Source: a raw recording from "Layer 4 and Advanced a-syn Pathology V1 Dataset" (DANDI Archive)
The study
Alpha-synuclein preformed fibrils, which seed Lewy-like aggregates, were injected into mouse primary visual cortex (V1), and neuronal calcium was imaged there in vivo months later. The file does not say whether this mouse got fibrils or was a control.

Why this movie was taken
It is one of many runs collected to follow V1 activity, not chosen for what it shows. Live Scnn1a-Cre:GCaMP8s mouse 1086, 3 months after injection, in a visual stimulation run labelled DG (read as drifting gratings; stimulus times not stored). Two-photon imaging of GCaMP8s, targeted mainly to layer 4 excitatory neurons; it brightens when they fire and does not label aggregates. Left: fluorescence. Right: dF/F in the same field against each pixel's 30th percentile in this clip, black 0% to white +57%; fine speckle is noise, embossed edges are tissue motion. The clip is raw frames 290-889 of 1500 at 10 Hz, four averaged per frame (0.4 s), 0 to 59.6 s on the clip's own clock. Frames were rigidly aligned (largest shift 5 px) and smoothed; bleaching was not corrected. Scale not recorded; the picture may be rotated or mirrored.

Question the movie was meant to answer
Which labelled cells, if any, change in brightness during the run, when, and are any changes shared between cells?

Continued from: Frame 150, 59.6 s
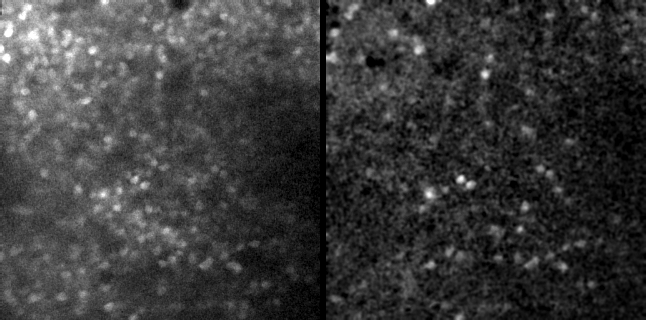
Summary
Layer 4 excitatory neurons in V1 receive thalamic and local recurrent input; calcium entry during spiking brightens their GCaMP8s. Here a small, changing subset of neurons fired in bouts mostly under about 2.5 s, some lasting several seconds, over diffuse signal that rose and fell across the field. About half a dozen somata stood out strongly at 0 s. Recruitment was broadest at 5.2 to 8.0 s, 30.0 to 31.6 s and 58.8 to 59.6 s, with smaller groups at 11.6, 22.4, 24.4, 42.8 and 44.8 s. The deepest troughs fell near 9.6, 13.2, 26.0, 36.8 and 49.2 s. Active membership turned over, but some cells came back: the touching pair bright at 0 to 8 s was quiet at 12.4 s, fired again between 14.4 and 20 s, and one of its somata was active again near 22 and 30 s. A late central neuron was strongly active from 42.0 s, weak by 45.6 s, stronger at 47.2 s, ran a long bout from about 49.2 to 57.2 s, and resumed at 58.0 s. In the diffuse rises almost all labelled somata brightened by about the same fraction as the tissue round them. Shared drive to fine processes is plausible; blood flow, optics or slight displacement may contribute.

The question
The movie answers this in good part. Roughly 80 to 110 somata, of nearly 400 resolvable ones, rise clearly above their surroundings for at least two consecutive frames. The clearest stay bright as the background falls: the side-group neuron at 12.4 s, a central soma at 16.8 s, the late central neuron at 43.2 s, and that neuron with two upper ones at 54.4 to 56.4 s. Some changes are shared. More cells are active together at 4.8 to 8.0 s, 30.0 to 31.6 s, 58.8 to 59.6 s and briefly at 33.2, 34.8 and 44.8 to 45.2 s than independently shifted traces would give, whereas the groups at 11.6 and 42.8 s could be chance. Pairwise coupling is weak on average (correlation about 0.06), and durations differ even between touching cells. The field-wide changes cannot be cleanly read as activity: cells that look dark at 18.0, 42.0, 54.8 and 58.0 s rise less than their surroundings rather than losing signal, so movement is not shown to drive them, but blood-flow changes can alter even calcium-insensitive GFP (PMC12119086). Similar rises occur in a spontaneous run of this mouse, so they need no grating. Stimulus locking, tuning and any fibril effect cannot be judged.

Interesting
First, somata often become distinct after diffuse signal rises and outlast it (11.6 to 12.4, 42.8 to 43.2, 58.8 to 59.6 s). Across the clip the number of active somata follows diffuse signal best about 0.4 s later and stays related for over a second. Input to fine processes could precede somatic spiking. Confidence is moderate for the order and low for the cause; faster multi-plane imaging with a calcium-insensitive red marker would test it.

Second, close neighbours overlap but hand over dominance (5.6, 16.4 to 20.0 and 58.4 to 59.6 s). This could reflect shared input with different tuning or local inhibition. I am fairly confident of the unequal timing, not its cause; neuropil-corrected traces over repeated, timed gratings would test it.

Third, the touching pair, the late central neuron and an upper neuron bright at both 54.4 and 59.6 s fire repeatedly while other cells change. They might share a preferred stimulus, be unusually excitable, or follow arousal. Confidence is moderate for recurrence and low for cause; stimulus, pupil and running records, with targeted patch recording, could separate these.

